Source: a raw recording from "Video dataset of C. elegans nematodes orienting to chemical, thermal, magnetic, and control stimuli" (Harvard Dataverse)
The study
The authors film groups of wild-type C. elegans in chemical, thermal or magnetic gradients and in matching controls, and track animal centroids to compare migration strategies.

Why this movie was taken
It is one of several repeat diacetyl assays. Nominally 20-30 day-1 adult N2 worms were placed in a droplet at the centre of a 10 cm square of agar; they can crawl away only once it is absorbed, at an unrecorded time. Diacetyl (0.1%, an attractant) was painted along one plate edge, out of view, 25 min earlier; its direction in the image is unknown. No fluorescent marker: worms are small bright curves that merge when clumped and may leave or re-enter the view. About 36 mm is seen, roughly 56 µm/pixel (inferred). 360 frames, 5 s apart, 0 to 29 min 55 s (inferred; no timestamps); body undulations are not resolved. Blurred-background subtraction and 70% dimming of static background also dim worms that stay put and leave dark halos around clumps. Fixed lines, scratches and dots are taken to be plate features, reflections or pen marks of unknown meaning.

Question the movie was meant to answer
How do the worms move from the release point over time in a diacetyl gradient, and do their movements favour any direction?

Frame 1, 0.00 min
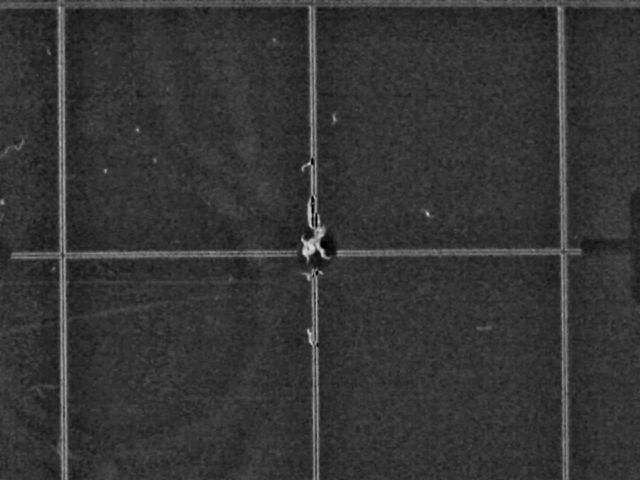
Each adult C. elegans is a roughly 1 mm crawler that pushes against the agar with dorsoventral waves of its body-wall muscle. From other work, the paired AWA neurons sense low diacetyl through the receptor ODR-10 and pulse when the odour rises, while the AWC neurons respond when it falls; AWA activity suppresses turns and AWC activity accompanies reversals [PMC6054637]. By comparing odour over time as it moves, and by gentle steering, a worm can climb the gradient. The experiment asks whether a group leaving one point drifts together toward the unseen source or simply spreads.

At this first frame most of the group probably still sits at the release point, where several bodies overlap in a tangle about 2 mm across with ends projecting in different directions, too merged to count. A few worm-like curves already lie outside it, just above and below and a few millimetres away along the vertical line, so some animals have probably escaped the droplet's surface tension. Their closeness to that line could reflect chance, handling or a plate feature. Fainter curves and dots farther out may be worms or debris; only movement will tell. One frame shows positions, not headings, so no directional preference can be read yet.

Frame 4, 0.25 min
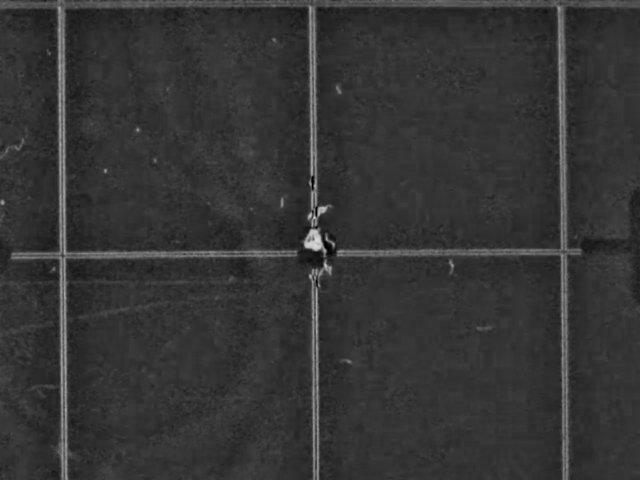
At least four adults are now clearly crawling freely, while the rest of the group is still caught in the clump. The free worms cover roughly 2.5-3.5 mm of path in 15 s, about 0.15-0.25 mm/s, a pace typical of forward runs off food, in which motor circuits send bending waves from head to tail.

Their headings differ. Two run downward and to the right, one on each side of the horizontal line, and a third leaves the vertical line down and to the left. The fourth climbs about 2.5 mm, then drops back nearly 1 mm, probably a reversal or sharp turn, though its head cannot be resolved. Four short paths cannot show a gradient response.

At the release point, bodies flex and rearrange, and a few extend from or sit beside the compact mass, so escape may be starting there too. The far-left squiggle and several dots have not moved, so they are probably debris, whereas the bright spot to the right was a worm. Worms leaving the vertical line show it does not confine them.

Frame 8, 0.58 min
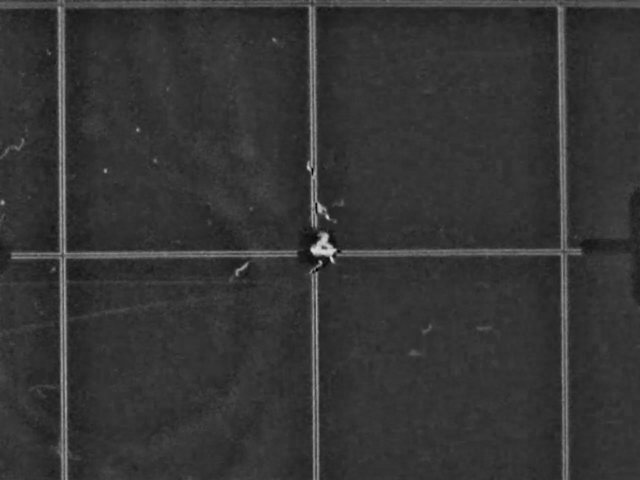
Four free adults are making sustained runs. Three each cover about 3.5-4.5 mm in 20 s, keeping the earlier pace of roughly 0.2 mm/s with no resolved reversal. Two of them bend their paths gradually. The one to the right of the release point swings from downward to down-left, while the lower one levels off rightward and then slightly upward, bringing them within about 1.5 mm. Such curves could come from odour-guided steering, or simply from an intrinsic bias in body bending. The third runs down-left across the horizontal line. The fourth, which had doubled back above, fades but can still be followed: it turns right and runs about 5 mm at roughly 0.26 mm/s, so that brief backward step was a reorientation and not a stop. The four headings still differ.

The clump keeps reshaping, and bodies beside it stretch out, lie across the line or touch it again, consistent with contact or residual liquid holding them. A fainter worm separates from the small group just above, suggesting piecemeal release rather than a coordinated departure.

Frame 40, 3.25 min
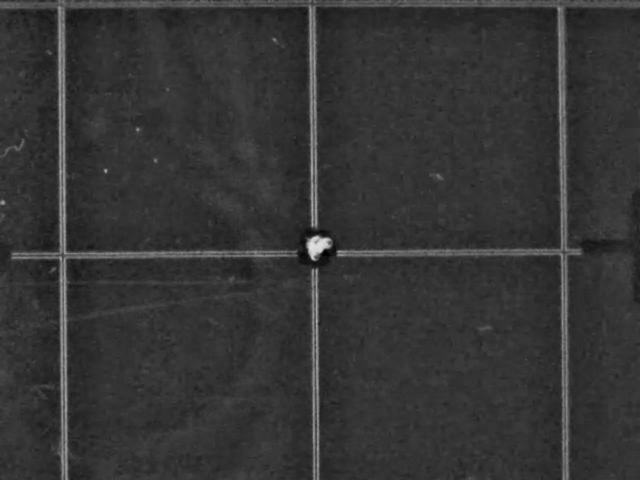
The release point has become a trap again. The bodies above it touch the clump by about 0.75 min and those below are gone by 1.00 min, with no matching worms nearby, so they were probably drawn back in, weakening my earlier reading of piecemeal release. From then on, no clear escape is seen. The clump stays compact but its outline keeps changing, so the animals are active but held. Because N2 carries an NPR-1 variant that suppresses social aggregation, residual liquid and surface tension probably explain this better than attraction.

The five free animals disperse separately. The one running down-left turns, runs right across the vertical line at about 0.2 mm/s, then descends and leaves past the bottom at about 2.8 min. Of the pair on the lower right, one runs up and right to the far side and is lost by about 2.4 min; the other hooks left, winds back and forth near the bottom and leaves there just before 3 min. The uppermost worm runs on toward the upper right. The fifth lingers near the upper line for over a minute, then runs right at nearly 0.2 mm/s, resembling a switch from local search to a run.

Rightward movement recurs, but with only five worms and an unknown source this is not yet a bias.

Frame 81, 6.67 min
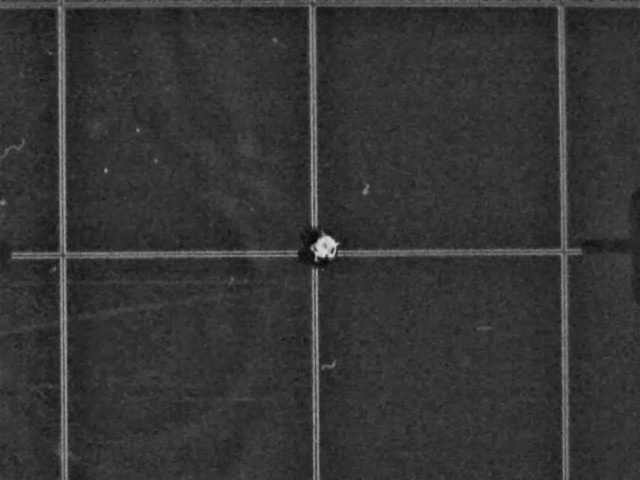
The held group begins to loosen, and at least three adults get away one at a time. The first slips off the clump's upper right at about 3.4 min, while the mass is still compact, and runs right at roughly 0.27 mm/s before turning down and winding along the lower right. The clump is again compact at 4.42 min, splays between about 5.0 and 6.1 min with whole bodies projecting, and regathers by 6.67 min with gaps and free ends, its centre about 0.4 mm further right. Drying liquid could explain this: as capillary bridges weaken, body-wall muscle bends worms outward, but contact or leftover fluid pulls many back.

The other two escapes fall within the splaying. One worm appears just below the clump at 5.0 min, passes to its right and upward, then turns locally 4-5 mm away. Another leaves the lower right near 6.1 min and runs down to about 6.7 mm below by 6.67 min.

The worm that had run right earlier curves down, then right again, and is lost at the right edge by about 5.3 min. Free worms occupy almost only the right half, but two of the three escapees left from that side, headings there are mixed and the sample is small: no demonstrated chemotaxis.

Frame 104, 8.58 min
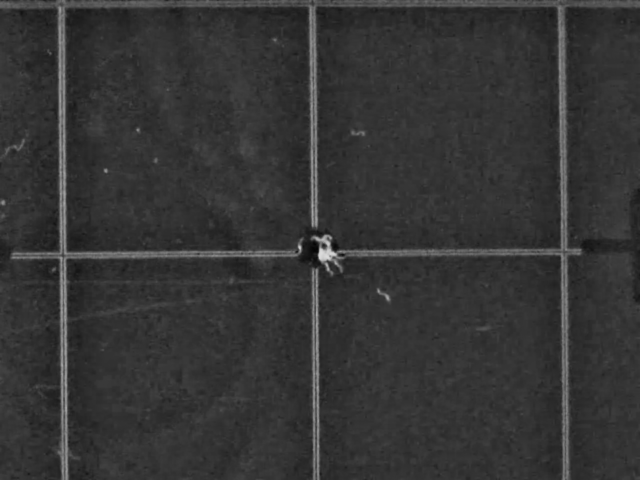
Contact and probably residual liquid still hold most of the group. A body stretches from the clump at 7.00 min and lies free about 2 mm below it by 7.33 min, but it touches the mass again by 7.42 min and is then lost in it, a clear recapture. The clump regathers until 8.25 min, then splays by 8.58 min, with one worm apart on its left and several bodies reaching down and right.

Beyond it, free animals are in different locomotor states. The worm below the release point runs up-right for about half a minute at 0.2-0.3 mm/s, curves round to descend about 5 mm, then turns right again toward the view's edge by 7.92 min. The one up and right advances only about 3 mm upward, looking rounded at 7.00-7.33 min, which suggests deep bends during local turning.

A third worm leaves the clump's upper right at about 7.8 min and arcs clockwise at roughly 0.27 mm/s: right, down, then back left toward the clump by 8.58 min, about 12 mm of path that ends only some 4 mm from where it began. Rightward occupancy recurs, but both runners turned, so a shared bias remains unproven.

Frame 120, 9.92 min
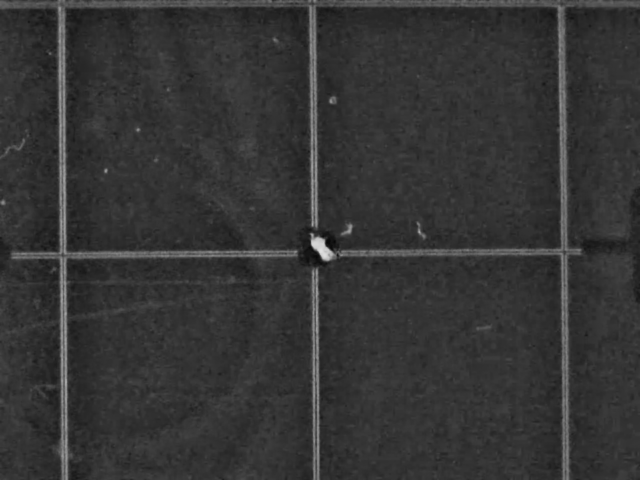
Worms now pass both ways between the clump and open agar, so escape is reversible. The animal below and right of the release point runs straight back at nearly 0.3 mm/s and joins the mass within 10 s. A body apart on the right at 9.00 min is touching again 5 s later. Another leaves the lower side by 9.33 min, turns about 3 mm out and touches the mass again by 9.58 min; a body then bends out of the clump's right side, perhaps the same animal, and a worm lies free there by 9.92 min. Residual liquid probably recaptures those that touch it.

One escape holds. A worm works free of the clump's top, lies about 2 mm above it at 9.50 min, runs right, then curves downward at about 0.27 mm/s. The animal farther up still searches locally, netting only about 2.3 mm in 80 s. It looks rounded at 9.00 and 9.92 min, consistent with the deep omega bends worms use to reorient.

Headings remain mixed, and returns to the release point argue against a steady common drift so far.

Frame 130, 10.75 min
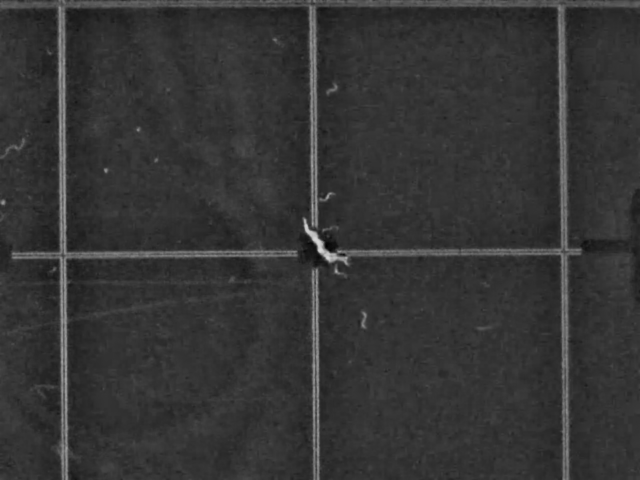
The held group is loosening further, but still not dispersing. The compact mass splays within 10 s, and by 10.75 min its bodies form a crooked strand about 3.5 mm long. Probably fewer capillary bridges now bind them as liquid dries, so bending bodies slide past each other and stay joined mainly end to side; whether the mass holds fewer worms cannot be counted.

Two worms lie free at 10.50 min, one above and one to the right. One probably then crosses up and left at roughly 0.27 mm/s rather than continuing outward. By 10.75 min one lies about 2.5 mm above, with fainter bodies just above and below the strand.

The earlier escapee keeps descending at about 0.25 mm/s, apart from a slower stretch around 10.2-10.3 min, then apparently doubles back, regaining nearly 3 mm up and left in 10 s, by a sharp turn or long reversal. The upper worm unrolls but nets under 1 mm, so local search continues. These turns still reveal no shared direction.

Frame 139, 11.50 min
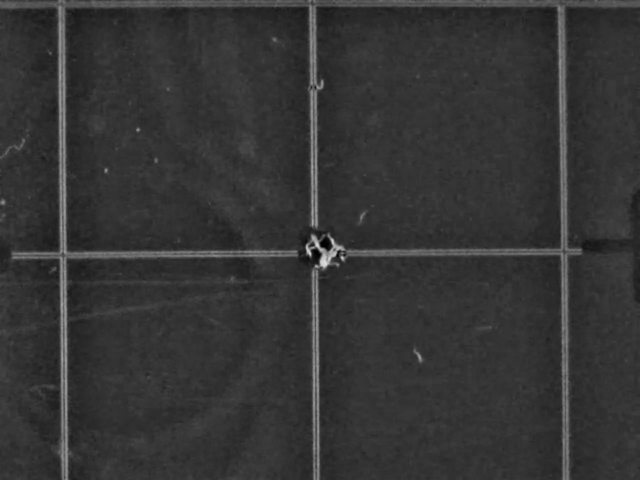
The release point is leaking worms faster than before, but it still takes many back. By 11.17 min four animals lie free within a few millimetres on its right, and by 11.50 min only one remains close by while another runs farther out. One of the four moves down toward the mass before disappearing, and another holds still for 10 s first, so recapture is likely. The held bodies now form an open network with gaps, as expected if drying liquid binds them only where they touch.

The escapee that doubled back keeps rising at about 0.2 mm/s, apparently beside a newly freed worm, to the horizontal line by 11.00 min. The pair then probably splits: one animal is too far down and right at 11.17 min to have just left the clump. It descends over 4 mm by 11.50 min, curving slightly left. The far upper worm still searches locally. A brief shared heading that breaks within 20 s is weak evidence for odour guidance.

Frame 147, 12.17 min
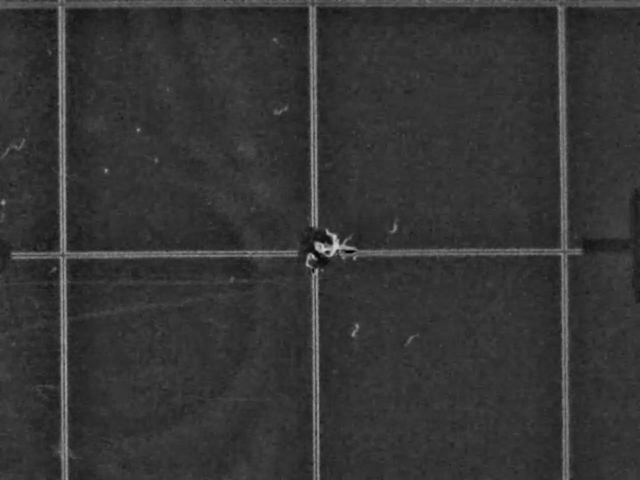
The clump is starting to break apart: by 12.17 min a hooked body lies separated at its lower left, while the main branched mass has shifted right. This fits drying liquid losing its hold. The worm near the clump at 11.50 min apparently runs back into it, and a second animal just above disappears by 11.75 min, so recapture probably continues.

Two newly free adults leave the right side from about 11.9-12.1 min at roughly 0.26-0.28 mm/s, one downward and then down-left, the other up-right. Exits from that side could fill the right half without any odour response.

The descending escapee swings left through a U-turn over about 25 s and heads back up at nearly full speed, a curving run rather than a resolved reversal. Odour steering or an intrinsic bending bias could produce it. The upper worm crosses left of the vertical line, then shuttles back and forth by about 1 mm, still in local search. Headings remain mixed.

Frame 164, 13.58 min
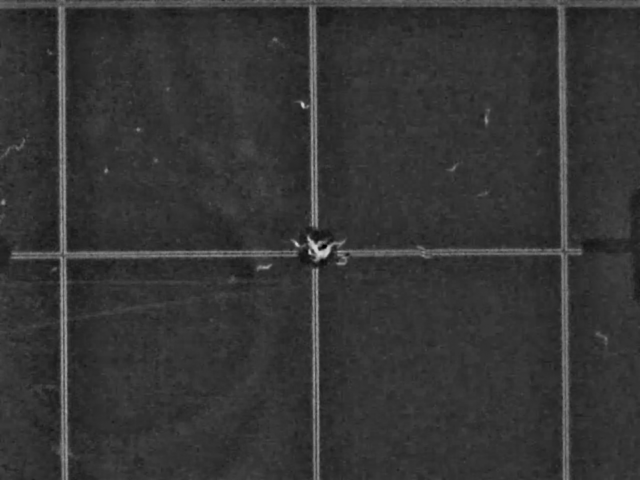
Escape now outpaces recapture: about four animals were free at 12.17 min and about eight are at 13.58 min. Three leave the clump's right side in single file between about 12.9 and 13.3 min. The first two follow nearly the same path up-right, one some 4 mm behind the other; the third sets out after them, then turns down-right. Another pulls out of the left side at about 13.4 min and lies about 3 mm away by 13.58 min, so exits are not confined to the right. The hooked body rejoined or cannot be followed, so my "starting to break apart" was premature; the mass splits in two at 13.33 min and reconnects, as weakening liquid bridges would allow.

Earlier escapees keep crawling at roughly 0.25 mm/s but turn repeatedly. The up-right animal probably loops right, up, left and down, then runs right again. Another doubles back at lower right before heading right, while a third sweeps past the clump and arcs upward. The upper worm curls at 12.42 min, probably an omega turn, and nets only about 1.3 mm, still searching locally.

Most free worms occupy the right half, and two even share a heading, yet the loops and other headings do not establish a climb toward diacetyl.

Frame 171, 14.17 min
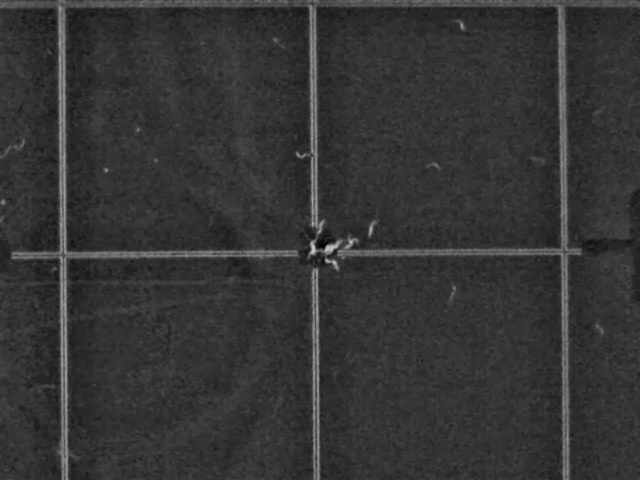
Escape and recapture now run close to balance, with about eight adults free at both ends of the interval. The worm that had left on the left side turns round and runs right into the clump by 13.83 min, so that exit lasted only about 25 s. Another emerges from the top, then curves right at about 0.3 mm/s, while a second leaves up-right by 14.17 min. The held bodies stretch rightward into two masses joined by a thin strand, as weakening liquid bridges would allow.

Farther out, the two worms in file keep running up-right to the far side, and the leader is lost there. Two others approach within about 1 mm in the upper right, then one runs up-left and the other down-right. Both lower-right worms descend, then double back upward around 14.0 min. One roughly retraces its path, suggesting a long reversal, though a sharp turn is possible. The upper worm zigzags across the vertical line, netting nearly 3 mm downward, so its search is less local. These near-simultaneous turns may be coincidental; headings still diverge.

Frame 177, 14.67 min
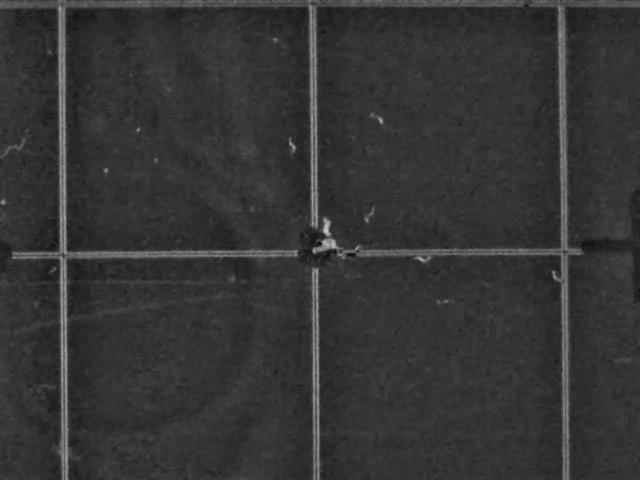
Free worms alternate forward runs with reorientation, while the release point still holds much of the group. Two escapees pass within about 0.7 mm of each other near the horizontal line on the right, one heading down and the other right, then separate on smooth arcs at roughly 0.27-0.33 mm/s. They probably met similar odour there yet took opposite sideways headings, weak evidence against strong shared steering, though a biased random walk allows it.

Two worms just up-right of the clump also part. One continues upward; the other rounds up at 14.50 min, probably in an omega turn, and runs about 2 mm back toward the clump. The worm near the vertical line runs left, then turns back right, and the top worm loops before reaching the upper edge.

At the release point, one animal stretches out and leaves rightward at about 0.25 mm/s; a body briefly separate below disappears, perhaps recaptured. The two joined masses draw together again, so residual liquid probably still binds them.

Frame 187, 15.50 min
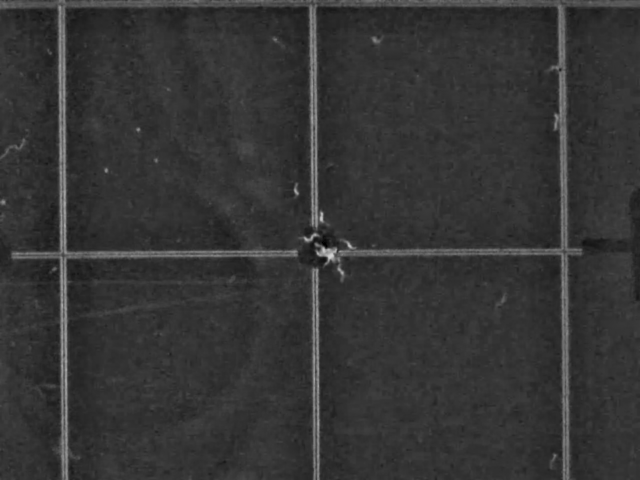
The held group is splaying again, and free worms disperse along turning paths. The mass curls into a compact ring by 15.09 min, then opens within about 10 s. By 15.50 min, bodies project or lie apart above, left, right and lower right, so release is no longer confined to the right, as expected if weakening liquid bridges let bending bodies slip past one another. The worm that ran back toward the clump skirts its right side, curls just below it and is then lost against it, probably recaptured.

One free adult, if correctly linked, makes a nearly complete clockwise loop: about 15 mm of path at 0.3 mm/s nets only 3 mm. Sustained bending bias could produce this; efficient gradient climbing would not. The worm that had just left the clump rightward keeps going, right and then up, for roughly 11 mm, nearly crossing the looping animal's track. The looper's former crossing partner, by contrast, abandons its rightward run, swings left, then descends toward the bottom edge. A worm probably re-entering from the top runs down-right, then right. The worm left of the vertical line doubles back, and an upper one curls, probably to reorient. Right-half occupancy persists without a common heading.

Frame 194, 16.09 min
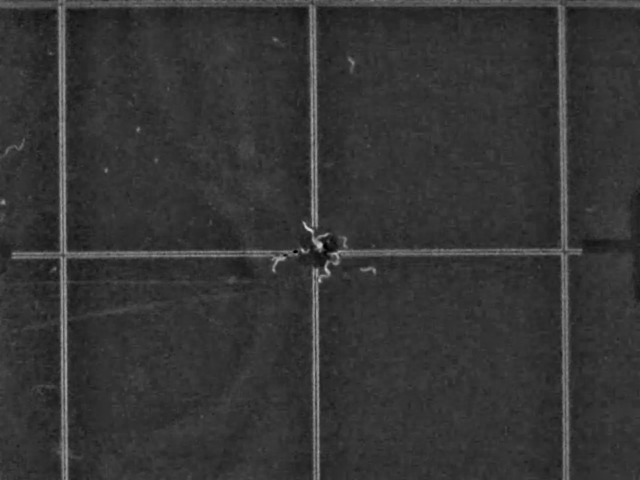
The release point is finally opening up: the dense mass breaks into a loose ring of separately bending adults, leaving only a small knot by 16.09 min. Probably too little liquid remains to bridge many bodies, so each can crawl independently. Two animals now lie over 2 mm to the left, apparently having moved outward along the horizontal line, and another leaves down-right at about 0.15-0.2 mm/s. Recapture continues: the worm up-left of the clump curls for several seconds, probably an omega turn, then runs right to rejoin it.

Farther out, two adults on the right run up-right, one trailing the other, at up to about 0.3 mm/s and leave view near the top. A third first drops down-left, doubles back and also runs up-right; the bottom worm runs right until lost at the edge. The upper worm instead reaches the vertical line, turns and returns down-right. This rightward agreement is the clearest so far, but it is brief, and the new leftward exits weaken any group-wide bias.

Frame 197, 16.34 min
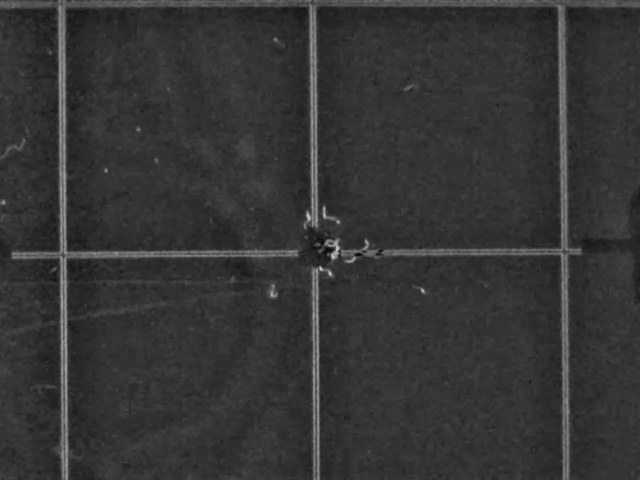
The residual liquid is probably failing as a trap. Bodies coil into a tight ring on the left of the release point at 16.17 min, but open it within 5 s. By 16.34 min the remaining knot lies on the right, leaving most of the left half bare. Two separate adults lie above it, one climbing at about 0.17 mm/s and the other sharply bent. One lies just below, and probably two lie on the right beside the horizontal line, so about eight are now free.

Farther out, two animals run persistently: the upper one swings from down-right to right, and the lower-right one goes right, then down-right, both speeding up to about 0.25-0.3 mm/s. On the left, only one worm remains traceable; it runs downward, then folds nearly in place, probably reorienting. My two leftward exits may therefore have overcounted or included a returner. The two rightward runs recur alongside upward and downward exits, so a shared bias remains unproven.

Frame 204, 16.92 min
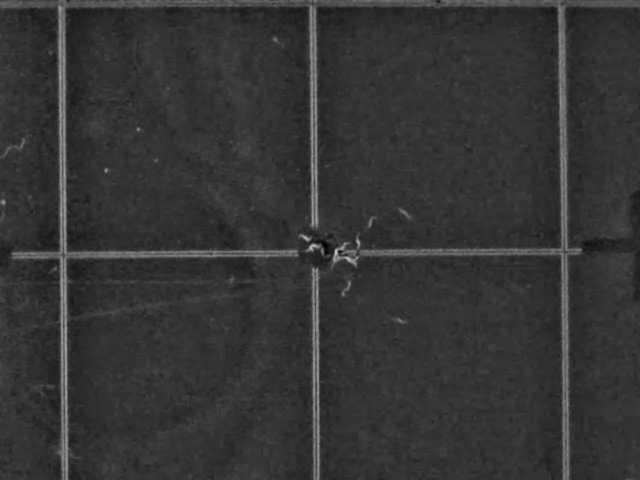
The held group now separates into two parts, but recapture continues. Bodies bunch at the lower side at 16.50 min, string out, and knot again at 16.75 min. By 16.92 min two or so lie at the original site while a branched group touches about 1.8 mm to its right. Residual liquid is probably too thin to hold one mass but still links touching worms, so calling the trap failing was a little early.

The left-hand worm finishes reorienting, runs up-right at about 0.27 mm/s and apparently rejoins the mass, leaving no traceable free worm on the left. The lower-right runner abandons its rightward course, curves down-left, then probably heads back up-left toward the group. The far upper worm swings upward and leaves the view.

Just up-right of the group, one animal runs right at roughly 0.22-0.3 mm/s while another lingers. A probable new escapee runs down-right, and another lies below the branched group. Occupancy is strongly rightward, but both earlier rightward runs ended and animals still turn back, so odour-guided drift remains unproven.

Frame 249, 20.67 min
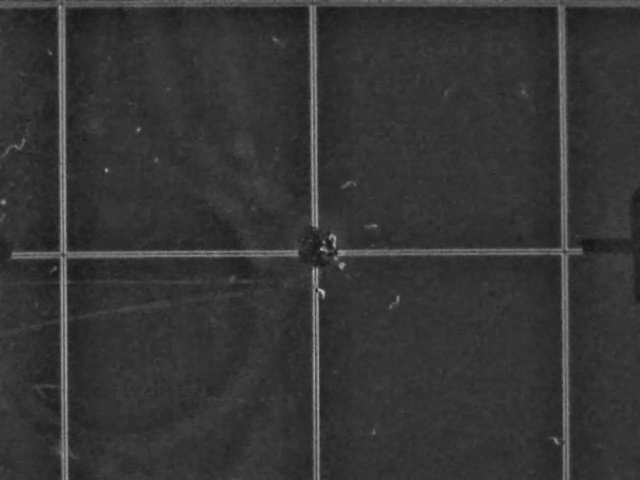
The liquid trap is now losing its hold, and most of the group has probably dispersed. The branched group that lay to the right is gone by 17.50 min, as worms appear down-right and a ring of bodies remains at the release site. By 18.17 min separate bodies lie around the site's rim on nearly every side, each apparently bending on its own, and by 18.84 min only a small knot is left. Bodies are more conspicuous again at 20.00 min, so recapture or contact continues, but at 20.67 min perhaps two to four remain (dimming may hide others).

Around nine adults now appear free, several within a few millimetres of the site. Three crawl out across the bottom edge between 17.5 and 18.6 min, but worms also come in across it: one at about 17.9 min and three into the lower left between 19.0 and 19.8 min. Animals beyond the view are therefore still wandering, and some of these may be returners. One worm arcs up-right, swings left and comes down along the vertical line to within 4 mm of the site; another makes more than one counterclockwise turn in the upper right, spending 32 mm of path to net 9 mm. Occupancy is again mainly rightward, but turning paths and two-way traffic at the edge resemble dispersal more than a shared climb toward diacetyl.

